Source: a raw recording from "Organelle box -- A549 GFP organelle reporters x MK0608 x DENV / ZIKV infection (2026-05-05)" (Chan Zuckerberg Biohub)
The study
Live A549 human lung adenocarcinoma cells, each well carrying one GFP organelle marker and one mCherry virus reporter, are imaged in 3D every 6 h with or without dengue or Zika virus, and with the replication inhibitor MK-0608 or its solvent DMSO.

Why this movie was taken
It is one of 15 fields from well E4 (Zika virus plus DMSO), part of a systematic collection; nobody chose it for its content. Uninfected wells with DMSO (E2) or 30 uM MK-0608 (E3) were filmed with the same marker. Top left: GFP-SEC61B (endoplasmic reticulum), maximum projection that may not span the whole cell depth. Top right: label-free phase, one plane. Bottom left: mCherry pAL17, a ZIKV translocation sensor; from general knowledge, not the record, such sensors are anchored in the ER and move into the nucleus once the viral protease cuts them. Bottom right: merge, GFP green, mCherry magenta. Spinning-disk confocal, 0.353 µm per pixel, gamma 0.7, bright parts can saturate. Four frames at 0, 6, 12 and 18 h after the first; filming began a few hours after virus addition, dose not given. Cells can move, divide or detach unseen between frames; bleaching, drift and focus are uncorrected.

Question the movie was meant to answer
In a well given Zika virus without drug, do the ER marker, the sensor's location and the cells' appearance change over 18 h, and if so when and in which cells?

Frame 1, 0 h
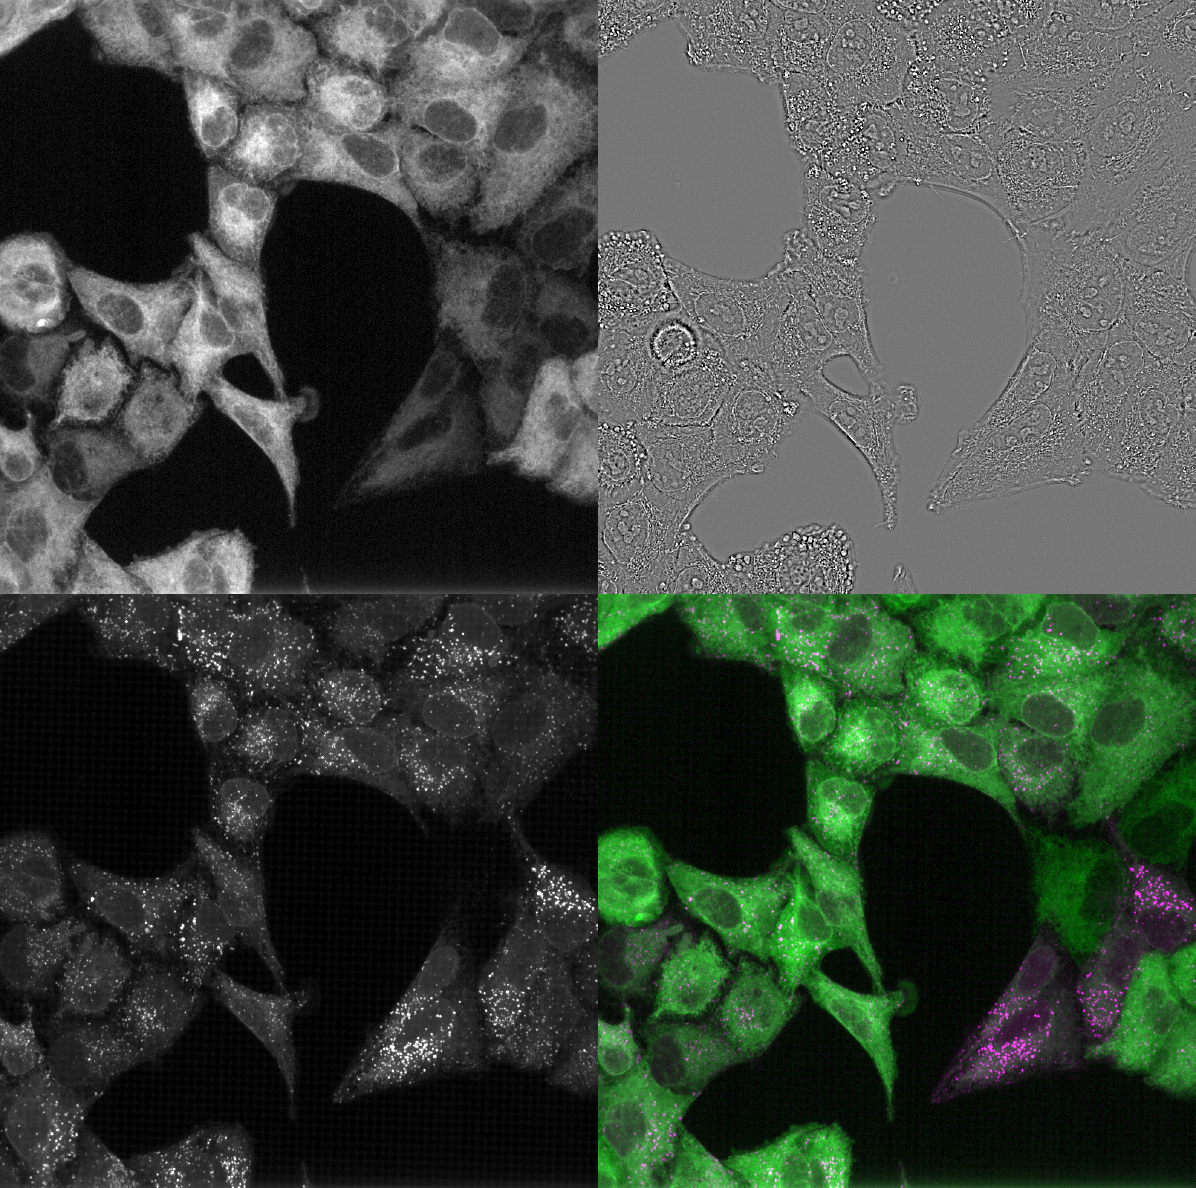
A549 cells, a lung epithelial line, are growing as a sheet with gaps, and the system under test is their endoplasmic reticulum, the membrane on which Zika virus makes its proteins and copies its RNA. SEC61B, a subunit of the channel that passes new proteins into the ER, marks this network. Zika translates its genome there into one polyprotein, which is cut partly by the viral NS2B-3 protease. From other work, flaviviruses then fold ER membrane into replication compartments, often beside the nucleus. The sensor should report protease activity by releasing mCherry into the nucleus, so the test is whether ER shape and sensor location change together, cell by cell.

At this point the ER looks largely ordinary: SEC61B spreads through the cytoplasm, outlines many nuclear envelopes and leaves nuclei dark. A few compact cells have stronger signal beside the nucleus, which may simply reflect thickness in the projection. The sensor lies mostly in cytoplasmic puncta, probably lysosomes holding degraded sensor, over a faint diffuse signal. Some nuclei carry weak mCherry but none clearly stands out, so there is no convincing cleavage yet. Expression varies: several cells beside the large gap have little SEC61B but abundant sensor. Most cells are spread and attached, with one rounded body among them, so infection cannot yet be recognised.

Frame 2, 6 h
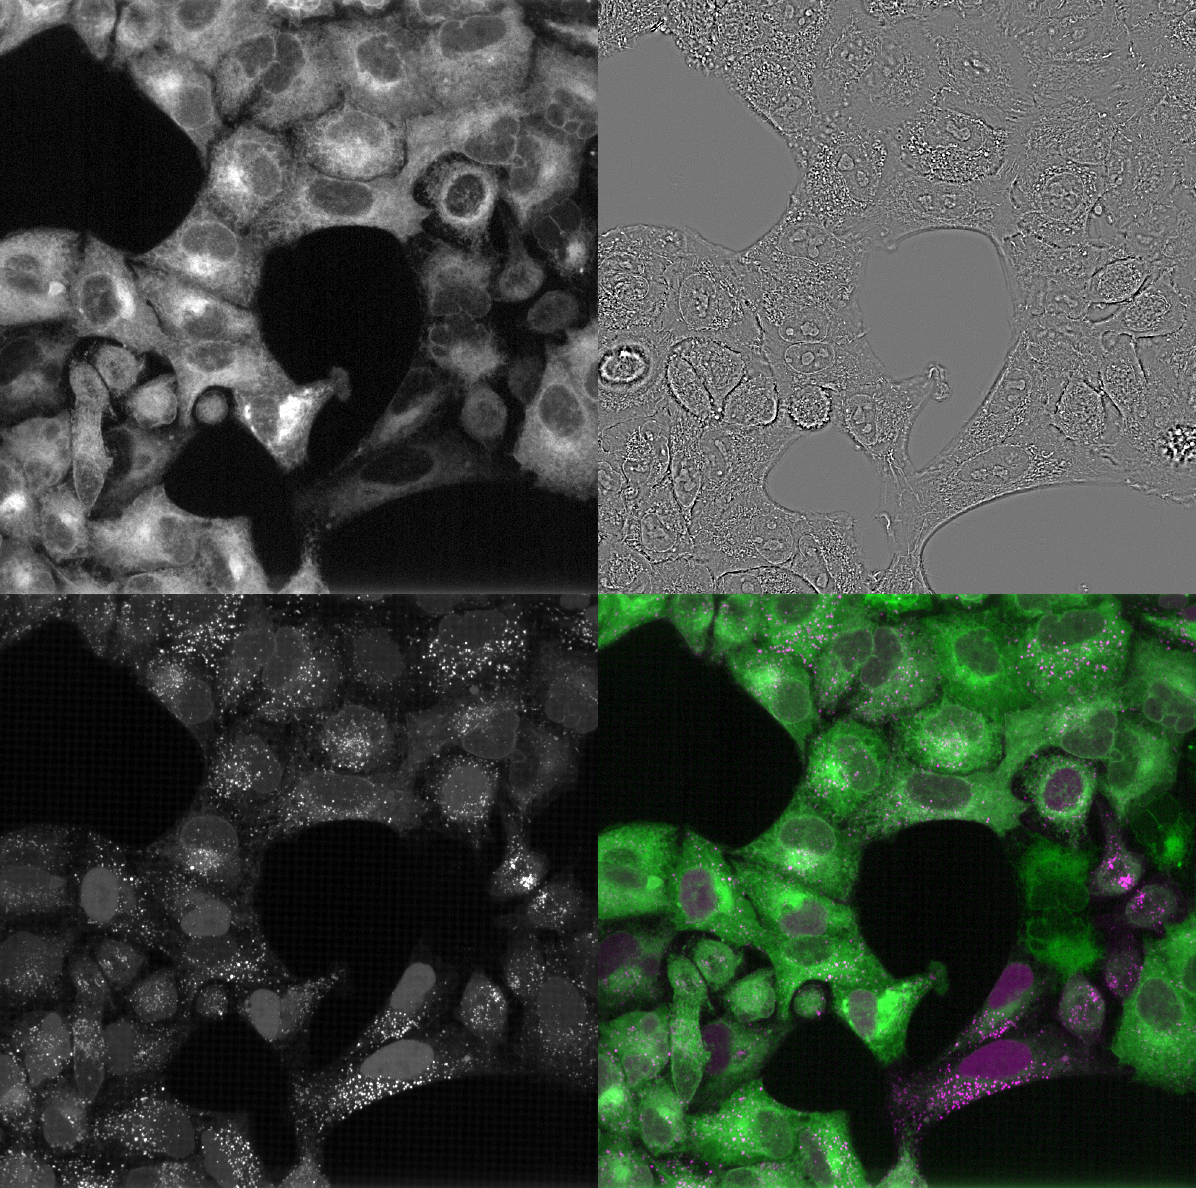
Zika protease has probably become active in a subset of cells, because the sensor now fills their nuclei. The clearest are the two elongated, low-SEC61B cells beside the large gap, where nuclear sensor has roughly doubled since 0 h, the cell at the tip of the narrow bridge, two cells further along that bridge, and a compact cell just beyond the gap whose SEC61B forms a ring around the nucleus. Most spread cells keep dim nuclei. Cytoplasmic puncta persist, as expected if they hold older, degraded sensor.

In the bridge cells, SEC61B has also gathered into dense patches beside the nucleus, most strikingly at the tip, where ER was fairly even at 0 h. This fits membrane being drawn into viral replication sites, though thickness could contribute. The coupling is imperfect: some cells have a perinuclear patch with little nuclear sensor, and the elongated pair show only modest ER clustering.

Several other cells have become compact, including sensor-rich ones right of the gap. Most of them lack a filled nucleus, and division can also leave cells small and round, so this is not yet evidence of viral killing. Two facing cells with lobed nuclei right of the gap, where a single sensor-free cell lay at 0 h, are probably recent daughters. They carry almost no sensor and cannot report infection.

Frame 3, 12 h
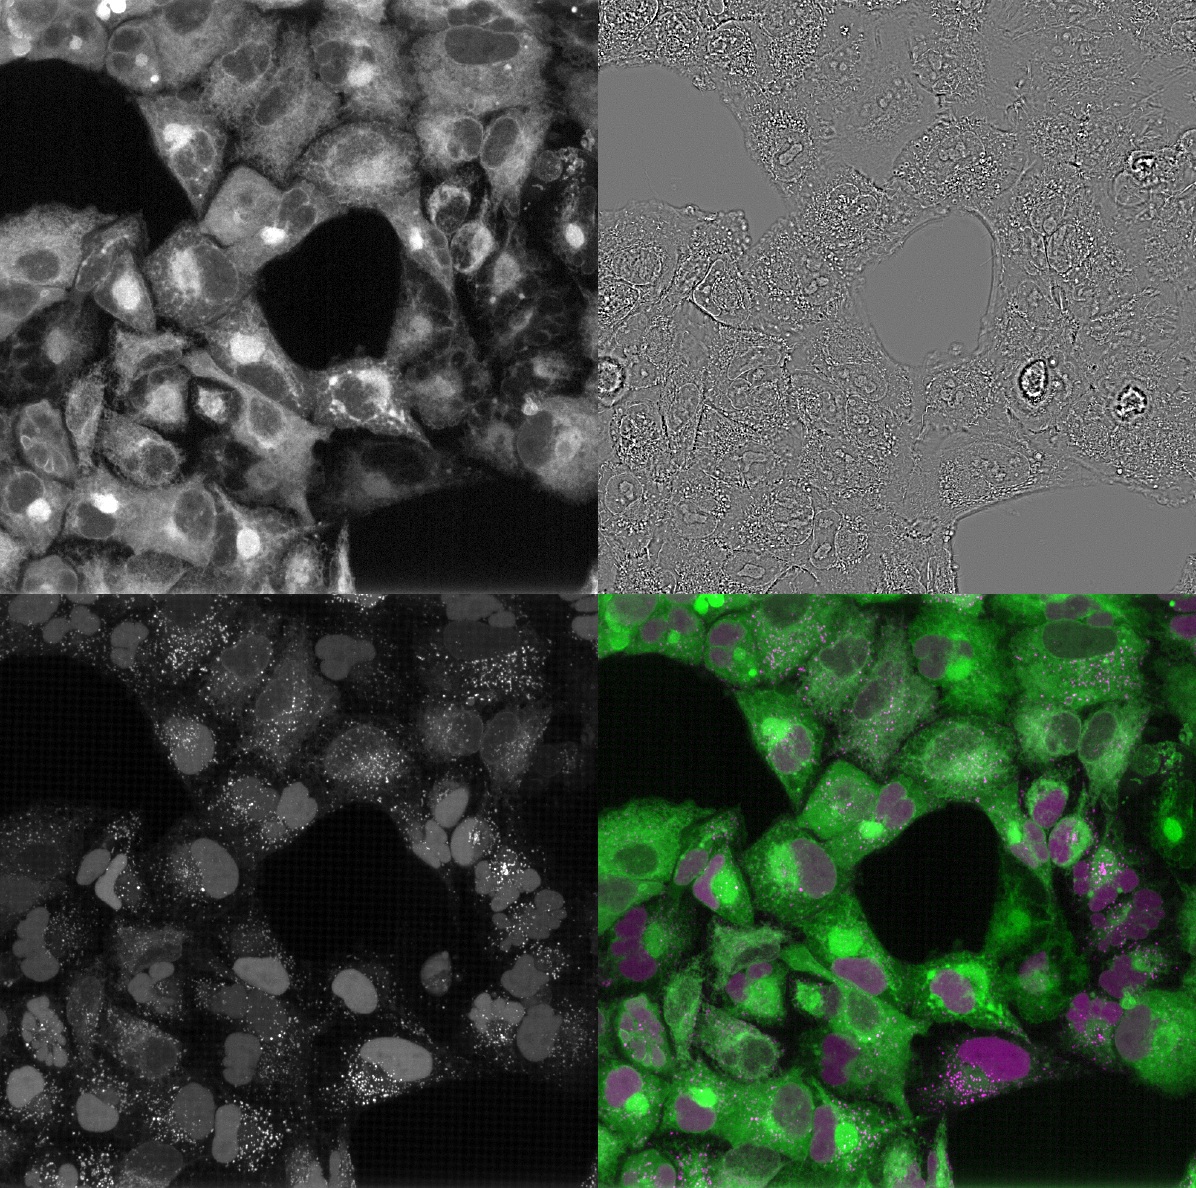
Zika infection has probably spread its effects through much of the sheet, because cleaved sensor now fills about 25 nuclei and the ER in most of those cells has been rebuilt. In more than a dozen cells, SEC61B has condensed from patches into a compact mass beside the nucleus, often indenting it, while the surrounding network looks thinner. Such collapse fits the perinuclear compartments into which flaviviruses concentrate ER in other cells (PMC10754076), although SEC61B cannot show the viral membranes themselves. The bridge-tip cell, if followed correctly, has clumps around its nucleus instead.

ER and sensor now agree better: most cells with a dense mass have a filled nucleus, while several with reticular ER keep dim nuclei. At least three cells with almost no sensor also carry a mass: one far to the right and two beside the gap, probably the sensor-free pair seen at 6 h. ER shape may therefore reveal infection the sensor cannot. Many sensor-filled nuclei are lobed, but lobed nuclei are also common in the uninfected wells, so lobing alone marks neither infection nor recent division.

The compact, sensor-rich cells right of the gap at 6 h appear to have spread again, with filled nuclei, so their rounding was probably not death. A few rounded bodies lie over the sheet, but most altered cells remain attached and the central gap has narrowed, so remodelling precedes any widespread death.

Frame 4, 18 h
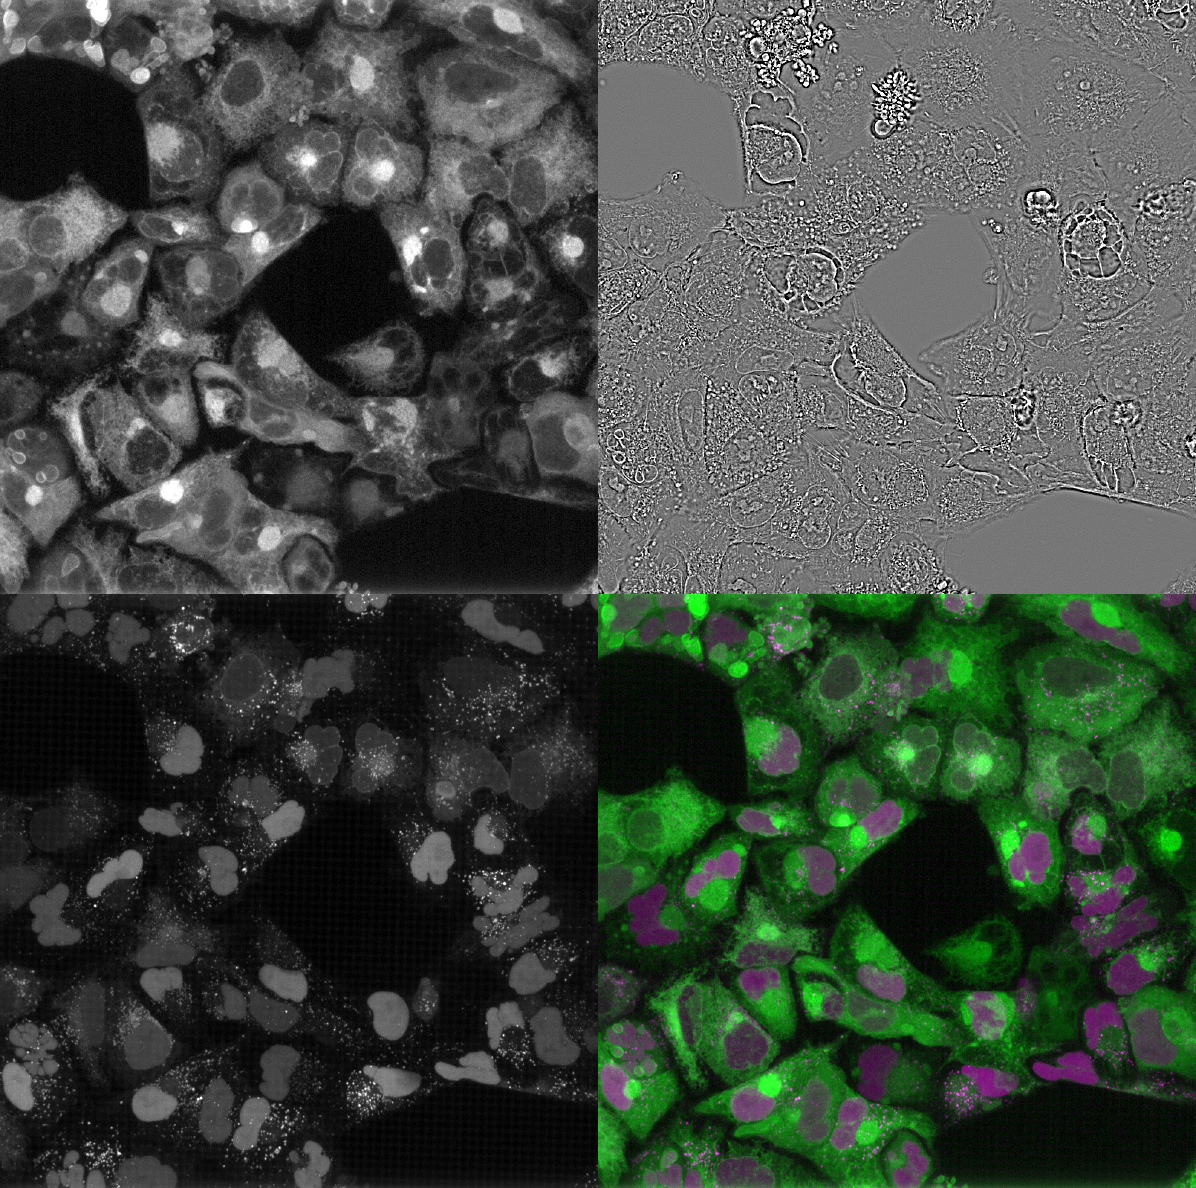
Infection is now probably moving from ER remodelling into cell damage, although most of the sheet is still attached. SEC61B has collapsed into masses in further cells, including two above the central gap whose lobed nuclei wrap around theirs. Nuclei there carry moderate sensor, whereas most of the older masses sit beside strongly filled nuclei. One cell at the gap's lower edge has a mass but almost no sensor; it is probably one of the sensor-free pair, so it says more about missing reporter than about missing protease.

At least two cells have become strongly vacuolated. Right of the gap, remaining ER is stretched into strands between dark spaces, and to the gap's left, phase shows clear compartments around the nucleus. Three more cells have clear spaces around a contracted body. All five have sensor-filled nuclei, so this damage falls in cells where protease has probably acted. Zika is known to cause ER-derived vacuolation and paraptosis-like death in other cells (PMC6971992), though SEC61B cannot show where these spaces come from. Near the top, blebbed bodies, one cluster still holding sensor puncta, suggest dying cells, but their infection history cannot be traced.

Several spread cells keep reticular ER and dim nuclei, so they are uninfected, lagging or resisting. Uninfected fields show no such vacuolated cells over 18 h, which favours a viral cause, but they do contain occasional rounded or granular bodies, so the blebbed bodies alone prove little.

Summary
Zika virus copies its RNA on ER membrane and cuts its polyprotein partly with NS2B-3 protease. Here SEC61B reports ER shape, and nuclear mCherry should report protease activity. At 0 h the ER was mostly reticular, and the sensor lay in cytoplasmic puncta over a faint diffuse signal. By 6 h cleaved sensor had probably filled about six nuclei, most clearly in two low-SEC61B cells beside the gap and in the bridge cells, where ER was gathering near the nucleus. By 12 h about 25 nuclei were filled, and more than a dozen cells held a compact juxtanuclear ER mass. By 18 h about 35 nuclei were filled, further cells had masses, several sensor-filled cells were vacuolated or contracted, and blebbed bodies suggested some death, yet most of the sheet stayed attached. The sequence fits protease activity and ER remodelling preceding damage, out of step between cells. Some cells kept reticular ER and dim nuclei throughout, though identities across 6 h gaps are uncertain.

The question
Largely answered. All three readouts change. Nuclear sensor and early ER clustering appear between 0 and 6 h in a minority, both become widespread by 12 h, and vacuolation and blebbed bodies are clearest at 18 h. Sensor and ER changes mostly coincide in the same cells, but not always: the low-SEC61B pair had filled nuclei with little ER clustering at 6 h, and some cells with an ER mass have almost no sensor. This movie alone cannot attribute the changes to virus, but three uninfected fields (two with DMSO, one with MK-0608) show no comparable wave of filled nuclei, dense ER masses or vacuolated cells over 18 h, while a second Zika field repeats them. A viral cause is therefore likely, although each condition compared is a single well. Events cannot be ordered finer than 6 h. Death is the weakest link: the blebbed bodies' histories were not followed, and uninfected fields also hold occasional rounded or granular bodies.

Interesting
First, many sensor-filled nuclei are lobed at 12 and 18 h, often wrapped around the ER mass. Lobed nuclei are also common in uninfected fields, so lobing itself is not a sign of infection. The mass may deepen an existing hollow, or simply settle in it. In infected A549 cells, replication vesicles gather on one side of the nucleus at the microtubule-organizing centre (PMC13288479), which would put them in such a hollow. I am confident of the shape, unsure of any viral contribution. Imaging DNA, lamin and microtubules every few minutes, in infected and uninfected cells, would separate these.

Second, several cells have a dense ER mass but almost no sensor, for example at the gap's lower edge at 18 h. Cells in that neighbourhood already lacked sensor at 0 h, so they are probably infected cells that never expressed enough reporter, and sensor counts would underestimate infection. I am moderately sure; staining for viral NS3 or double-stranded RNA in the same cells would test it.

Third, cytoplasmic puncta become sparser across the sheet, falling by about a third per cell area in 18 h, while their density does not fall in the uninfected fields. Bleaching is therefore an unlikely explanation. Cleavage may divert sensor from lysosomes, or infection may reduce sensor synthesis or change lysosomal turnover. I am confident of the loss, unsure of the cause; a lysosome dye and per-cell tracking would help.

